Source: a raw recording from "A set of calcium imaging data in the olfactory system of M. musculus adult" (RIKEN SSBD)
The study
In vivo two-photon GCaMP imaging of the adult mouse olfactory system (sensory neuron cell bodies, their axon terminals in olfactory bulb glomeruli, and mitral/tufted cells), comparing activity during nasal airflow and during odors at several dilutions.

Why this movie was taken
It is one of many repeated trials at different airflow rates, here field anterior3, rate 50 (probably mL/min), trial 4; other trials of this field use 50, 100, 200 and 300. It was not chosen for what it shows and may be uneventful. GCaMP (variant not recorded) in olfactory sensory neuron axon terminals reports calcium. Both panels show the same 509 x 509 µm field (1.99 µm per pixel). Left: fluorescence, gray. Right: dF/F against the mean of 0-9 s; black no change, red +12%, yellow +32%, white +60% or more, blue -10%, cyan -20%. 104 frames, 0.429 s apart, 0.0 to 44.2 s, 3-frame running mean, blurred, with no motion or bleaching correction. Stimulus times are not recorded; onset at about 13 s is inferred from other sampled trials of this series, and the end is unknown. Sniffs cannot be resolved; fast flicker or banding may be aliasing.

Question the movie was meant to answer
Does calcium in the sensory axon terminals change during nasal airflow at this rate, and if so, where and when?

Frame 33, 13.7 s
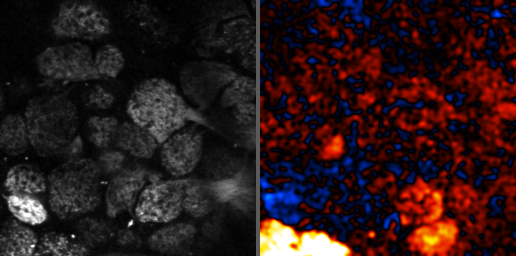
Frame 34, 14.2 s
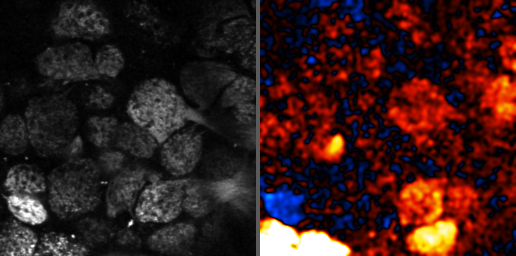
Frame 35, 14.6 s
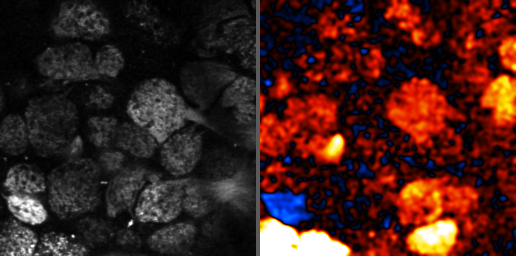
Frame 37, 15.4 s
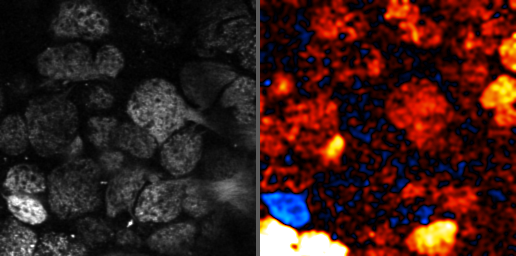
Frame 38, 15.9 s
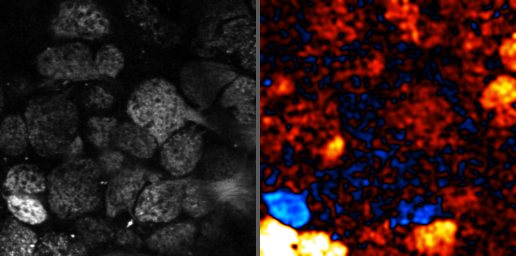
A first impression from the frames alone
Pure calcium decrease starts with the excitation, keeps deepening for about 9 s, and reverses near the inferred offset. Frames: without first rising, this glomerulus dips about 4% by 13.7 s, about 16% by 16.7 s and slightly more than 20% near 22.7 s. It shrinks to about 9% down by 25.7 s and is mostly recovered by 29 s. The dip fills its own outline. It keeps deepening while the excitation next door is already decaying, so its depth does not simply follow the neighbour's output. Knowledge: GCaMP normally clears faster than a 9 s ramp, and periglomerular GABA and dopamine can reduce presynaptic calcium entry. Inference: drive is withdrawn progressively from terminals with high tonic calcium (airflow-suppressed or airway-chemistry-sensitive sensory neurons, or odor washed out by clean air). Slow presynaptic inhibition, terminal acidification that dims GCaMP, or blood absorption are alternatives.

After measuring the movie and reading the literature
Airflow steadily dims one sensory glomerulus
In all six trials examined of one field in the mouse smell system, one bright cluster of sensory nerve endings loses calcium signal while air apparently flows through the nose, more at faster flow, and recovers when the flow seems to stop; why it does so was not tested.

The brightest glomerulus at lower left does what the first reader saw. Its fluorescence is flat until about 13.3 s, is down 3.5% at 13.7 s and 16% at 16.7 s, and reaches the display floor of -20% near 22.7 s. Because the color panel clips there and the gray panel saturates on this glomerulus, I used only unsaturated gray pixels: the minimum is about -24%. Recovery starts at about 24 s, leaving -9% at 25.7 s and -3% at 29 s. There is no first rise. One correction: it is not an even nine-second ramp. About four fifths of the fall is complete by 17 s, and the slow creep after that is absent in trial 50_2.

The effect repeats in all six movies: -21 to -25% at rate 50 (three), -28% at 100, -42% at 200 and -41% at 300 (one each). Images shift by less than a pixel, texture is kept, and the drop fades within about 16 um of the edge, so motion, focus and blood absorption are poor explanations. Diffuse dimming occurs elsewhere in two faster-flow trials but is weaker and not outlined. Of 16 sampled glomeruli, this is the only one with a large fall and no rise in every movie.

The cause is untested. At rate 50 the two neighbours rise by 200-300% and lose most of that signal while the dip deepens. A smoothed on-off pulse fits best with gain free per trial (R2 0.94), but smoothed neighbour activity fits nearly as well (0.90-0.91), and better with one gain for all rates (0.87 against 0.81). Three further results favor lateral inhibition: the dip lags the neighbours by 0.4-0.9 s, its near side falls first in 6 of 6, and the upper glomerulus of the pair also falls by 2.5-7% in 4 of 6. The lag is also what slow calcium clearance would give, the late dip has no gradient, and the upper glomerulus rises 14% at rate 300. I put reduced drive at the nose at about 50% and lateral inhibition at about 38%.

Decreases in sensory terminals are known for odors (Zak et al., the nearest paper opened), and tonic glomerular calcium influenced by airflow has been described. I found no report of one sensory glomerulus suppressed by graded airflow, but the source paper and its Fig. 1D could not be read and may show it. Only one field was available, with no no-flow trial, no recorded stimulus times and no calcium-insensitive reference.

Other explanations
(1) Slow lateral presynaptic inhibition (GABA-B or dopamine) from the strong neighbours, about 38%. For: adjacent; both larger at high rate; filtered neighbour signals fit R2 0.85-0.91; lag in 6 of 6 and deeper near side early in 6 of 6; the upper pair member falls 2.5-7% in 4 of 6; the glomerulus at x 150, y 205, beside the strong lower-right responder, undershoots by 6-13% after its rise in 4 of 6 (rates 50-100). Against: the upper pair member rises 14% at rate 300, where the neighbours are strongest and the dip deep; the x 150 undershoot is absent at 200 and 300, though its own excitation may mask it; no late near-far gradient. Zak et al. cite McGann 2005 for GABA-B reduction being largely intraglomerular.

(2) Blood absorption or flow change, about 4%. Broad dimming of 7-9% at the right of 100_3 and 200_4 shows slow diffuse signals exist, but the -24 to -42% dip has a sharp outline.

(3) Terminal acidification dimming GCaMP, about 4%. No excitation precedes it; not testable without a reference.

(4) Motion or focus, about 2%. Sub-pixel shift, kept texture; axial motion not directly measurable.

(5) Detector or display, about 2%. Row-mates do not dip and both panels agree.

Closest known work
Nearest opened: PMC7335155 (Zak 2020, passages opened). GCaMP3 in mouse sensory axon terminals; mentions inhibitory responses, more easily detected in glomeruli than in cell bodies. Same: net decreases in these terminals. Differs: odors and mixtures. Left as new: a decrease evoked by graded nasal airflow in one glomerulus.

PMC13116878 (2026, passages opened): tonic, glomerulus-specific basal calcium in awake mice, partly driven by airflow and sensory-neuron spiking; some glomeruli slightly increase or decrease with clean-air or odor manipulations, and odor-inhibited glomeruli are cited. Same: a tonic level that can go down. Differs: indicator in several cell types, manipulations of tens of minutes, and nostril plugging lowers activity at group level.

PMC7073388 (passages opened): sensory glomerular imaging with negatives set to zero in the response images; no such dip in the passages read.

PMC9352350 (passages opened): nothing on negative sensory responses in the passages read.

Inagaki et al. 2020 (cited in a check: widespread inhibition in mouse sensory neurons in vivo) and Xu et al. 2020 (not in the open collection) are probably the closest on odor-induced suppression; neither was opened.

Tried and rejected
Tested and not supported as the main cause: in-plane motion, loss of texture, repeated frames, light spread beyond the edge. The '-15%' in the dark ring just outside is mostly light from this glomerulus. Saturation and clipping are real and affect amplitude, so unsaturated gray pixels were used; this selection leaves the brightest pixels out. The 3-frame running mean smears onsets by about 0.4 s, and spatial blur mixes edges; neither can make a 10-s fall of one outlined glomerulus. Excerpting: only 6 movies of this series were opened, not chosen for the dip. Color decoding rests on inferred pivots checked against the gray panel.

Unresolved: filtered-neighbour models; near-side-first gradient and lag. Pre-stimulus correlation of the dip glomerulus with early-left was inconsistent (-0.34 to +0.68) and decides nothing; one early 10% crossing in 100_3 (11.2 s) is baseline noise. In 100_3 and 200_4 other weak diffuse patches also passed the fall-without-rise threshold. My first wording, that the upper pair member changes by only -1 to -4% at low rates, came from a longer window that includes onset; it is -2.5 to -7% at 17-23.5 s.

